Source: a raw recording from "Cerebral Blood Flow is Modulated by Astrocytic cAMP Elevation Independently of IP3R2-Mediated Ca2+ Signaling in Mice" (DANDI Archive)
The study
Astrocytes wrap the brain's blood vessels. The authors ask whether raising astrocyte cAMP changes vessel diameter in mouse cortex, and whether calcium release through the IP3 receptor type 2 is needed. They express bPAC, a bacterial enzyme that makes cAMP under blue light, in astrocytes by AAV.

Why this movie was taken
It is one of several two-channel recordings following astrocyte cAMP and calcium together around bPAC stimulation; it was not chosen for what it shows and may be uneventful. Male C57BL/6J mouse, 11 weeks, somatosensory cortex, two-photon imaging (980 nm listed) of one field. Left: Pink Flamindo, brighter when cAMP rises. Right: GCaMP, brighter when calcium rises. The clock runs 0 to 149, one 'second' per stored frame; the true interval and the scale are unknown. Both channels go dark at 36 to 38, probably detector shielding during the blue-light pulse, whose time is not stored. Frames 1-150 of 200 are shown, smoothed, with a separate fixed contrast for each panel and no motion or bleaching correction. Grain and fine ripples are detector noise. Whether the mouse was awake is not stated.

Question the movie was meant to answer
Does either the cAMP or the calcium signal in astrocytes differ before and after the blue-light period, and if so where and when?

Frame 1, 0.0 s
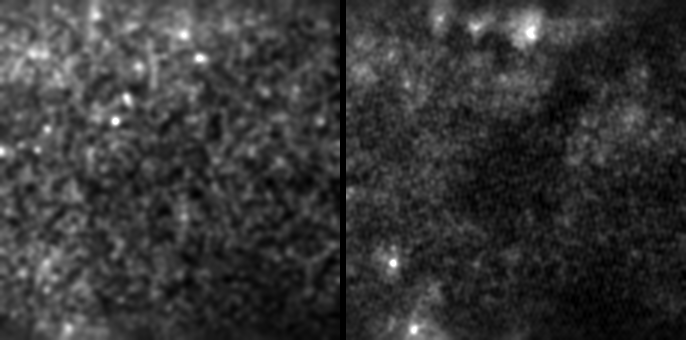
Astrocytes in somatosensory cortex fill the neuropil with fine, branching processes and press endfeet onto the blood vessels, so they sit between neurons and the circulation. At rest, their cAMP is set by adenylyl cyclases making it and phosphodiesterases breaking it down. In astrocytes generally, much of the large somatic calcium signal comes from endoplasmic reticulum stores through IP3R2, while fine processes also use other calcium sources. Here bPAC bypasses the cells' receptors: blue light should make it convert ATP to cAMP directly, and the two sensors ask whether cAMP rises and whether calcium follows.

This frame precedes the dark period and serves as a baseline, though one frame cannot show whether the cells are quiet. Pink Flamindo gives a weak, diffuse signal with no clear cell outlines; its few sharp puncta are probably aggregated sensor or autofluorescent granules rather than local cAMP. GCaMP is patchier, with a bright cluster near the upper edge and two compact spots at lower left that may be somata, thick processes or sensor deposits. These could hold more calcium or simply more sensor. The dim diagonal zone between GCaMP-rich territories could be a vessel, but poor expression or uneven focus would look the same.

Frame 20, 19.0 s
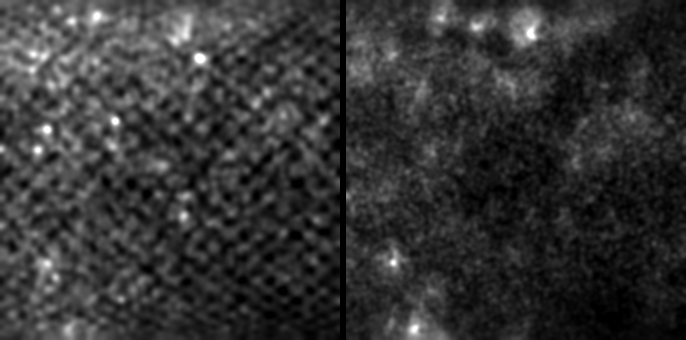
The astrocytes hold a steady baseline here: neither Pink Flamindo nor GCaMP shows a lasting rise before the dark period. cAMP production and breakdown are probably near balance, and the imaging laser does not seem to drive bPAC enough to make cAMP climb visibly, although this weak, noisy signal could hide a small or already established rise. The sharp Pink Flamindo puncta keep their positions while individual ones fade and return, which fits fixed sensor aggregates or autofluorescent granules sampled at low photon counts better than local cAMP events.

In GCaMP, the same bright structures and diffuse territories persist, and no calcium wave spreads between them. The largest body in the upper cluster now looks rounder, with an off-centre bright spot, so it may be a soma, but a slight focus shift could explain this. Faint neuropil patches vary no more than the frame-to-frame flicker, so small calcium events in fine processes remain unresolved. The dim diagonal zone also persists, suggesting anatomy or uneven expression rather than momentarily low calcium.

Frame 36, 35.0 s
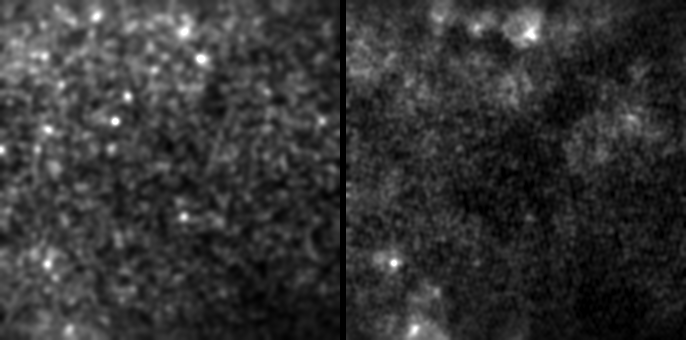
The astrocytes reach the dark period with no visible sign of rising cAMP or calcium. Pink Flamindo remains weak and diffuse, and the puncta that brighten or fade do so irregularly in place. GCaMP keeps the same bright bodies and diffuse territories; a small bright spot in the right-hand territory at 35 s is no clearer than the flicker and cannot be called a calcium event. This is the baseline for judging bPAC's effect, though slow drift or small local signals could be hidden.

Several compact spots lie at matching positions in both channels: the two at lower left, the off-centre spot in the large upper body and one neighbouring spot. In three of the four, the Pink Flamindo spot is close to one sixth as strong as its GCaMP partner. One shared ratio is what GCaMP light leaking into the Pink Flamindo detector would give, so these spots need not mark cAMP at all; granules with broad autofluorescence could also look alike. Other Pink Flamindo puncta lack a GCaMP partner, so they may be sensor aggregates.

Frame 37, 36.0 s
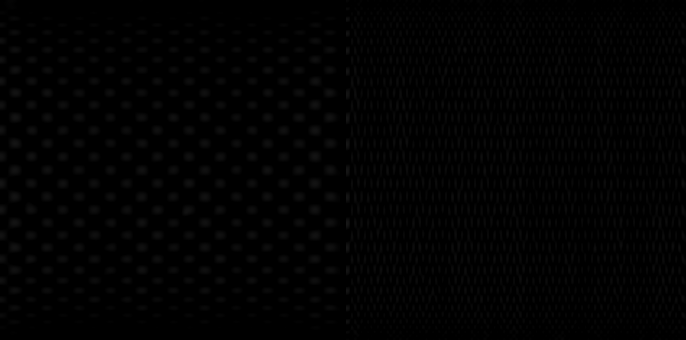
The astrocytes are hidden from view, and this is probably when bPAC receives its blue light. Both sensors go black within one frame, down to the fixed puncta. A fall in cAMP or calcium would not erase autofluorescent granules or sensor aggregates, so this is lost detection rather than a cell response; the faint regular lattice left behind carries no cell structure.

If the light is on, the flavin in bPAC's BLUF domain should absorb it and switch on the attached cyclase, which makes cAMP from ATP. In other work, bPAC stays active for some seconds after light ends, while phosphodiesterases remove the product. Astrocyte cAMP could therefore begin rising unseen here, activating PKA and Epac, and any very fast calcium response could also be missed. The first frames after the dark period will show only what persists, and the true onset cannot be timed.

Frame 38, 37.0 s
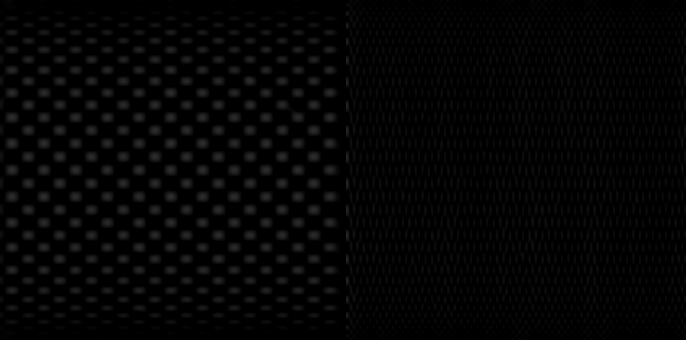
The astrocytes remain hidden, so this interval cannot show whether their cAMP or calcium has moved. The Pink Flamindo side is slightly brighter than at 36 s, but this is not a cAMP rise: the increase lies in an evenly spaced lattice that ignores cell territories and the fixed puncta, as electronic pickup would. GCaMP likewise shows no cell bodies or neuropil.

If blue light is reaching the tissue, bPAC is probably still making cAMP, and its level would climb until phosphodiesterases match production. In other cells, PKA can activate some phosphodiesterases, particularly long PDE4 forms, which limits such a rise. A longer hidden period therefore leaves room for cAMP to build up, or for a brief calcium transient to come and go, before the cells reappear. Since the true frame interval is unknown, the length of this gap is unknown too.

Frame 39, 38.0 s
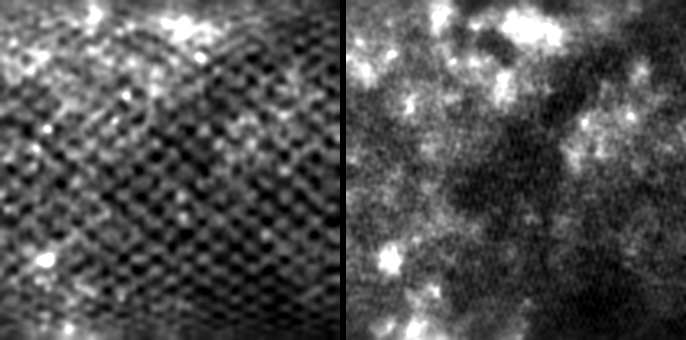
The astrocytes come back into view with their calcium sharply raised. GCaMP now stands about 2.4 times its earlier level above the dark-frame floor, and this is a minimum because the brightest bodies are clipped. The whole field brightens: the upper cluster, the upper lower-left body and the right-hand territory gain 150 to 180%, the lower body about 90%, and the dim diagonal zone doubles yet stays dim. A recovering detector would scale everything alike, and tissue movement would brighten some places and dim others; the field has moved by no more than a pixel. A calcium rise in many astrocytes at once, begun during the hidden interval, fits best, although blue light acting on the sensor is not excluded.

The trigger could be cAMP made by bPAC, or noradrenaline released as the light or shutter aroused the mouse.

Pink Flamindo is up by about a third, brightest where GCaMP is brightest and by about one sixth as much in raw signal, the ratio already seen in the matched spots. Most of this is therefore probably GCaMP bleed-through, so cAMP cannot yet be read from it.

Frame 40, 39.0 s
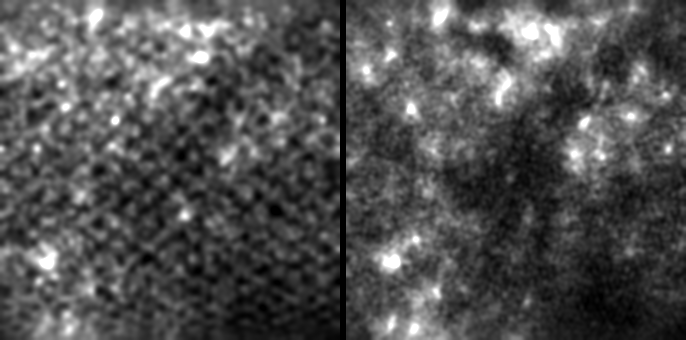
The astrocytes still hold high calcium, and their territories begin to part company. GCaMP keeps 92% of the rise seen at 38 s, but the upper cluster and the lower-left bodies have started down while the right-hand territory is almost unchanged. Cells or parts of cells clearing calcium at different rates would give this, with no wavefront passing between neighbours. As the haze of the clipped bodies eases, compact parts stand out, including an elongated body below the upper cluster, possibly a thick process or soma edge, and several spots in the right-hand territory. A slight focus change may add to this sharpening but cannot hold the whole field at more than twice its earlier level.

Pink Flamindo stays about a third above its pre-dark level even though the electronic lattice has halved, so the increase is not pickup. It again appears in the elongated body and the lower-left body, at the same one-sixth ratio to GCaMP. Bleed-through explains nearly all of it; a cAMP rise of a few per cent could lie underneath.

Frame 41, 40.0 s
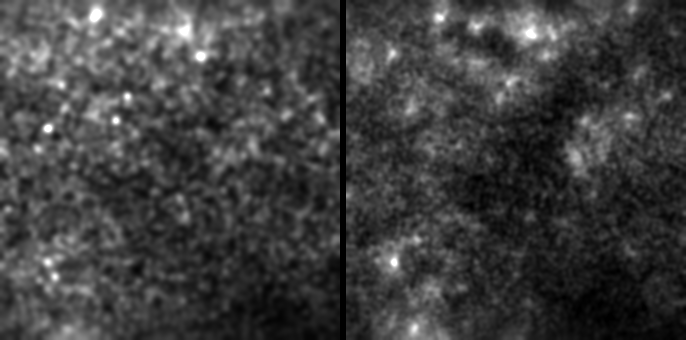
The astrocytes are clearing their calcium quickly. GCaMP across the field drops in one frame from 92% to about 32% of its peak rise. The fall is uneven: the lower of the two lower-left bodies is already near its earlier level, the upper cluster and upper lower-left body remain about 40% above theirs, and the right-hand territory about 60%. The elongated body breaks into fragments and the right-hand spots sink into a diffuse patch, but all in place, as expected when pumps and exchangers lower calcium. Tissue returning to focus would not leave each territory at a different stage of the same smooth decline.

Pink Flamindo falls with it and loses the elongated body, which supports bleed-through as the source of those matching shapes; sharp puncta at their old sites stand out again. Its remaining excess is slightly more than one sixth of the GCaMP excess. That could be a small cAMP rise emerging as the calcium signal clears, but in a single frame it is within the noise.

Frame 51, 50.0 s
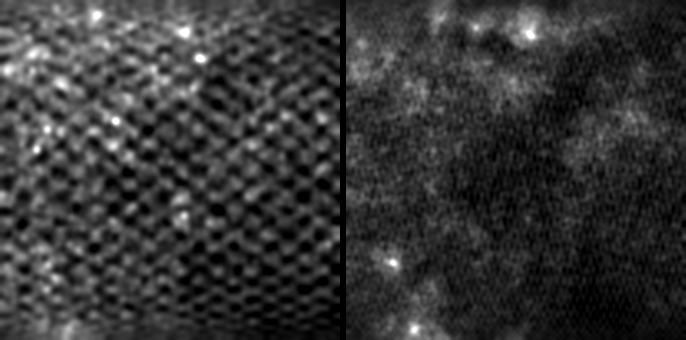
The astrocytes return almost to resting calcium, while a faint Pink Flamindo excess lingers. GCaMP falls to 14% of its peak rise at 41 s, 7% at 42 s and 2 to 3% at 43 to 44 s, then lifts again to about 8% above its pre-dark level between 45 and 50 s, mostly in the territories that responded before. This could be a weak second calcium rise.

Pink Flamindo decays more slowly. After allowing for bleed-through, it stays roughly 5% above its pre-dark level, most in the neuropil where the sensor is abundant and little where it is sparse. The lattice is absent until 49 s, so pickup does not cause this. A small cAMP rise that outlasts the calcium fits: in neurons, cAMP made by bPAC after a short flash falls by half in about 10 s (PMC8522238), with phosphodiesterases removing it. The true frame interval is unknown, so the two rates cannot be compared, and lingering photoactivation of the red sensor remains possible. The average shows this excess; single frames do not.

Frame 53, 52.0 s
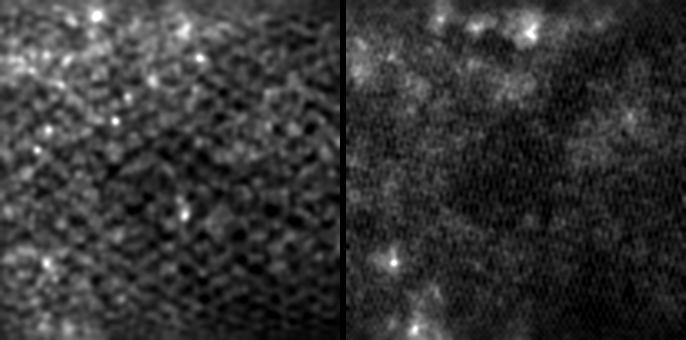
The astrocytes are completing their return to rest. As the lattice weakens at 52 s, Pink Flamindo is within frame-to-frame noise of its pre-dark level, with the familiar stronger diffuse signal on the upper left and the fixed puncta in their old places. If the faint excess after the dark period was cAMP, phosphodiesterases have probably removed most of it, though two frames cannot fix when.

In GCaMP, the small second lift is still present at 51 s and fading at 52 s: the whole field goes from about 12% to 5% above its pre-dark level, and the right-hand territory beside the dim diagonal zone from about 15% to 4%. At 51 s this territory lies several times its baseline scatter above rest, so it is more than flicker. A weak calcium rise in fine processes would do this, and so could slight movement or a small change in tissue background. The bodies of the upper cluster hold their shape, and no signal travels from one territory to the next.

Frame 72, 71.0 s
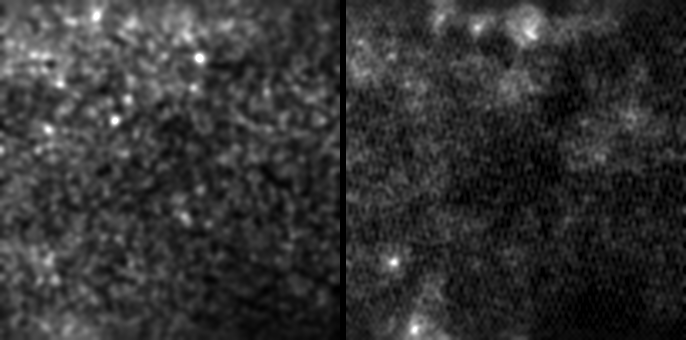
The astrocytes settle fully, with cAMP and calcium both back at rest by the end of this stretch. Pink Flamindo, corrected for bleed-through, is at its pre-dark level from about 53 s, so no slow cAMP build-up follows; the strong texture from 65 to 68 s is the pickup lattice, which vanishes by 70 s while the fixed puncta stay put. Phosphodiesterases have probably cleared whatever cAMP bPAC made.

GCaMP stays about 5% above its pre-dark level until roughly 62 s and then falls to it. The right-hand territory carries part of this, reaching about 10% above at 58 and 62 to 64 s and close to rest by 68 s. Weak calcium activity in fine processes is one explanation. The small spot in this territory comes and goes from frame to frame without any relation to how full the territory looks, so its changes are better read as photon noise than as axial movement or a calcium event. The large upper body holds its rounded outline, and nothing spreads in sequence between cells.

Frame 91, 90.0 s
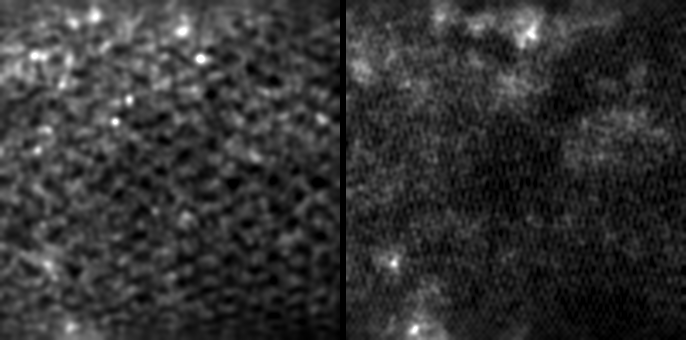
The astrocytes stay at their resting level, with no lasting rise in cAMP or calcium. Pink Flamindo's diffuse signal does not build across any territory between 71 and 83 s; the strong texture from 85 to 89 s, partly remaining at 90 s, is electronic pickup. Its puncta still fade and return in place, including the one matching the off-centre spot in the large upper body, so none marks a local cAMP rise.

In GCaMP, the right-hand territory keeps a steady average, within a few per cent of rest, while its small spot is strong in some frames and weak in others. These changes do not go with those of the cores at lower left, the upper body or the Pink Flamindo puncta, as they should if the tissue were moving in depth, so sparse photon sampling explains them best. The dark oval below the upper cluster persists throughout, so it is probably real anatomy, such as an unlabelled soma or small vessel.

A delayed cAMP-driven calcium response is becoming less likely, but a weak one could remain below the noise.

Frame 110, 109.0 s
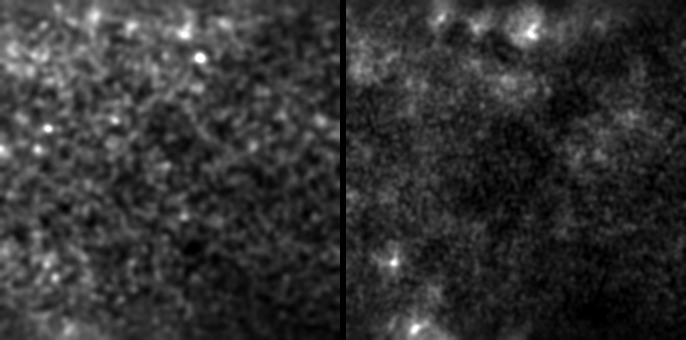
The astrocytes remain at rest, and their cAMP and calcium show no lasting departure from baseline. With the electronic lattice gone by 91 s, Pink Flamindo returns to its weak diffuse signal. The upper-left neuropil is slightly brighter at 96 s but only for that frame, whereas bPAC outpacing phosphodiesterases should have kept it raised. The puncta there brighten and fade independently at fixed sites, which supports static granules or sensor aggregates.

In GCaMP, the upper of the two lower-left bodies looks broader and its compact core weaker at 100 s, then the core is sharp again by 101 to 103 s. The dip is about a tenth of the core's height and other cores and puncta do not change with it, so it lies within photon noise and supports neither a calcium rise nor movement. The right-hand territory keeps its average signal, and nothing spreads to its neighbours. No calcium release is visible here; if any bPAC-made cAMP persists, it is below what Pink Flamindo can resolve.

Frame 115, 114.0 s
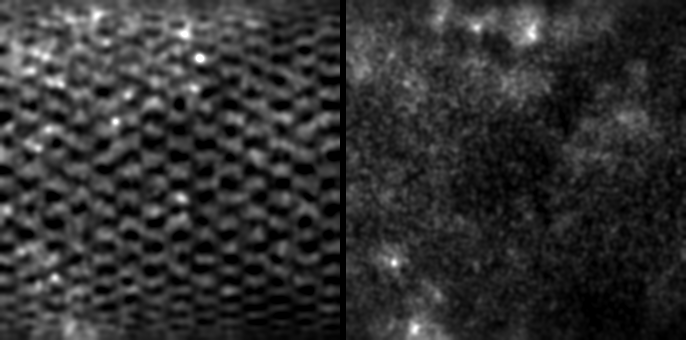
The astrocytes stay at rest in calcium, while their cAMP becomes unreadable rather than raised. From 110 s the electronic lattice builds across the whole Pink Flamindo field, strong by 112 to 114 s. It crosses cell territories evenly and darkens the gaps as much as it brightens the ridges, whereas cAMP made by bPAC should lift the diffuse signal within expressing cells. The fixed puncta still flicker in place through it, so a small cAMP change could be missed here.

GCaMP carries no matching change. In the right-hand territory the small spot persists from 110 to 113 s and is weak at 114 s, while the territory's average stays at its resting level. The apparent filling at 114 s is therefore the loss of one spot, within the flicker it has shown before, and not a calcium rise in fine processes. The lower-left bodies keep their compact cores throughout, and nothing spreads to neighbouring cells.

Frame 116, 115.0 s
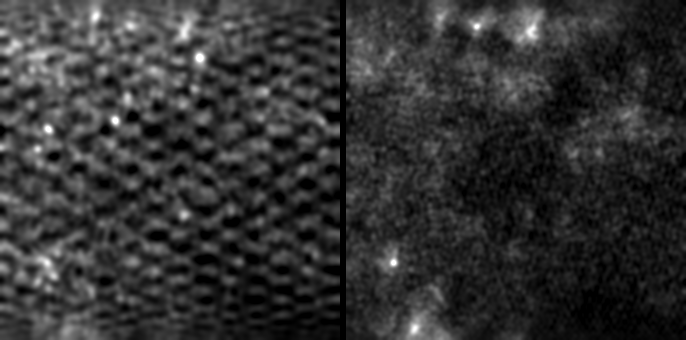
The astrocytes stay quiet, with no cAMP or calcium change that outlasts the flicker. The electronic lattice loosens over the Pink Flamindo field, but it still masks diffuse signal, so cAMP remains unreadable. Sharp puncta in the upper-left neuropil stand out more clearly than at 114 s, all at sites where they have been seen before. cAMP diffuses readily through cytoplasm, so such tight, fixed spots fit granules or sensor aggregates better than local bPAC output.

A streaky Pink Flamindo patch also brightens at the upper of the two lower-left bodies, by little more than that site's usual scatter. GCaMP there is unchanged, in both its compact core and the surrounding halo. A local cAMP rise without calcium is conceivable, but a single frame overlaid by lattice, at a site where both channels already coincide, cannot support it. The upper cluster and right-hand territory keep their diffuse GCaMP signal, with no spread between cells.

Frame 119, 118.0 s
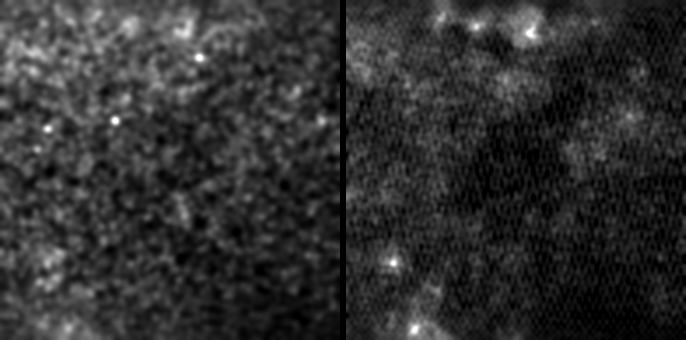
The astrocytes show no new cAMP or calcium response as Pink Flamindo becomes readable again. The lattice breaks up through 117 s and is gone by 118 s, leaving the familiar weak diffuse signal, stronger in the upper-left neuropil. Had bPAC-made cAMP been building behind the lattice since 110 s, these territories should now look brighter; they do not, although a small rise could still be missed. One left-hand punctum almost vanishes at 117 s and returns in place at 118 s, as a sparsely sampled granule or aggregate would.

The Pink Flamindo patch at the upper lower-left body is at its ordinary level from 116 to 118 s, so the 115 s brightening did not last. Some signal is always present there because GCaMP marks the same body and shared expression or bleed-through adds to it. In GCaMP that body's core and halo hold steady. A spot below the upper cluster shows only at 117 s, more than twice as strong as usual for that place; it may be a brief local event in a process or a chance burst of photons, and it does not spread.

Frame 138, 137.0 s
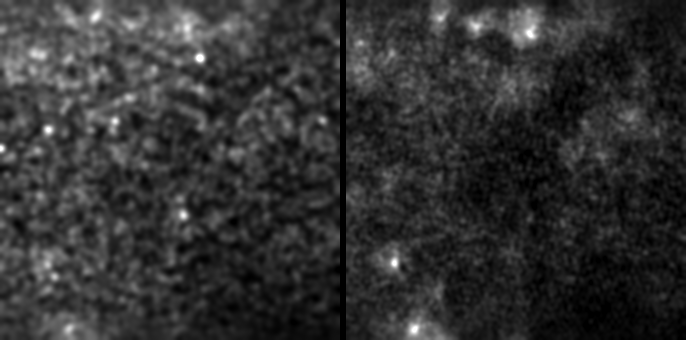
The astrocytes remain at rest to 137 s, with no sustained cAMP rise and no spreading calcium signal. Pink Flamindo is readable here, yet the diffuse signal across the neuropil does not climb. The patch at the upper lower-left body varies from frame to frame around its usual level, brighter at 123 to 124 s and ordinary again by 137 s, so it gives no support for a lasting local cAMP rise.

The Pink Flamindo puncta keep flickering at fixed sites. One in the central neuropil is clear at 134 and 137 s but faint at 133 and 135 s; another at the left edge is clear at 131, 134 and 137 s and nearly lost at 135 to 136 s; a third dims sharply at 130 s and recovers. They do not fade together, so granules or aggregates sampled by few photons explain this better than drift of the focal plane; diffusing cAMP should not stay so compact.

In GCaMP, the right-hand territory keeps the same average while its small spot comes and goes, and the lower-left cores and upper bodies persist. Any late response is therefore absent or below the noise.

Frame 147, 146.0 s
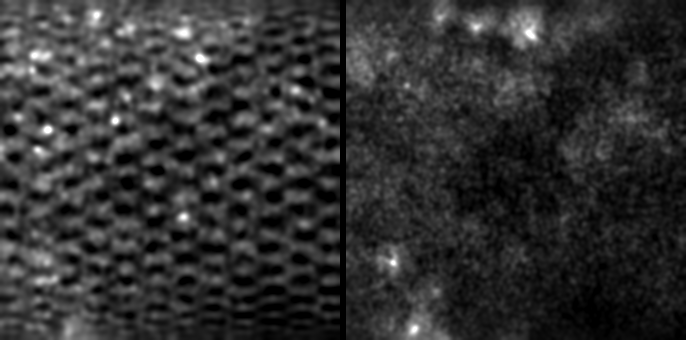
The astrocytes stay at rest as this stretch ends, with no lasting cAMP or calcium departure from baseline. Pink Flamindo is readable to about 142 s and its diffuse signal has not risen, so no late cAMP build-up is seen. From 143 s the electronic lattice grows again, and by 146 s it makes diffuse cAMP unreadable.

The fixed puncta argue against local cAMP events. The central one fades at 138 s and is clear again at 146 s, and a left-hand one nearly vanishes at 144 s before returning in place. They change independently of one another, as sparse photon sampling of fixed granules or aggregates would predict.

In GCaMP, the upper lower-left body's core weakens slightly at 144 s and recovers by 146 s, while the right-hand territory keeps its faint spot until it weakens at 146 s, with no change in the territory's average. A tiny upper-left spot shows at 143 and 146 s but not at 144 s. None spreads or lasts, so these frames add no sign of calcium release.

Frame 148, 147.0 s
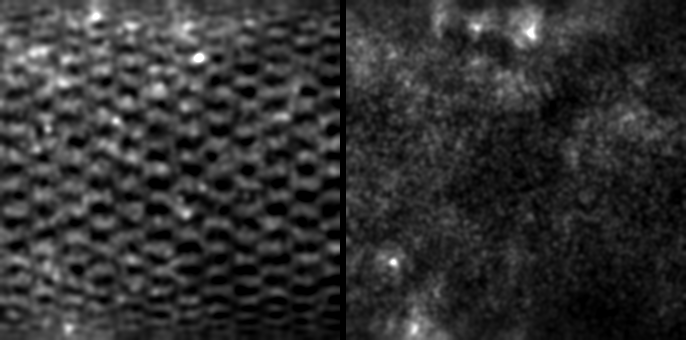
The astrocytes stay at rest, with no sign of cAMP building up or calcium spreading between cells. The Pink Flamindo lattice changes its arrangement between 146 and 147 s but still covers expressing and dim areas alike, so diffuse cAMP cannot be read here.

Two left-hand puncta and, more weakly, the central one dim within one frame, while the sharp one below the upper edge stays bright. Cytoplasmic cAMP falling at isolated points is unlikely; granules or aggregates sampled by few photons and partly masked by the lattice fit better. The Pink Flamindo spot matching the large upper body's off-centre spot also blurs although its GCaMP partner stays bright. Bleed-through would make that spot only about as strong as the lattice texture around it, so its loss for a frame does not argue against bleed-through.

In GCaMP, the tiny upper-left spot fades, the lower-left cores persist and the right-hand territory stays diffuse, with its average unchanged. Nothing in this frame points to calcium release.

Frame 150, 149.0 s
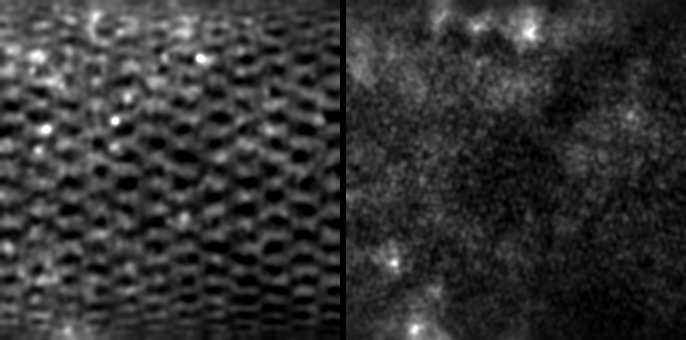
The astrocytes end this stretch at rest. Two left-hand Pink Flamindo puncta recover in place by 148 to 149 s, while a neighbour to their right weakens at 148 s and is bright at 149 s. This staggered recovery fits sparse photon sampling of fixed granules or aggregates better than movement. The pickup lattice still hides diffuse cAMP.

In GCaMP, the right-hand territory regains a faint spot, and neuropil below the upper cluster and at the upper left looks slightly fuller at 149 s, but the field average stays within its earlier variation and nothing spreads.

The one clear response of these cells therefore lies far behind: the calcium rise already under way at 38 s, nearly over by 42 s, with a faint, slower Pink Flamindo excess gone by the early 50s. Since then neither sensor has shown a lasting rise. The calcium rise cannot be assigned to bPAC without a light-only control, and a small late cAMP change could still be hidden; the last 50 frames are not shown.

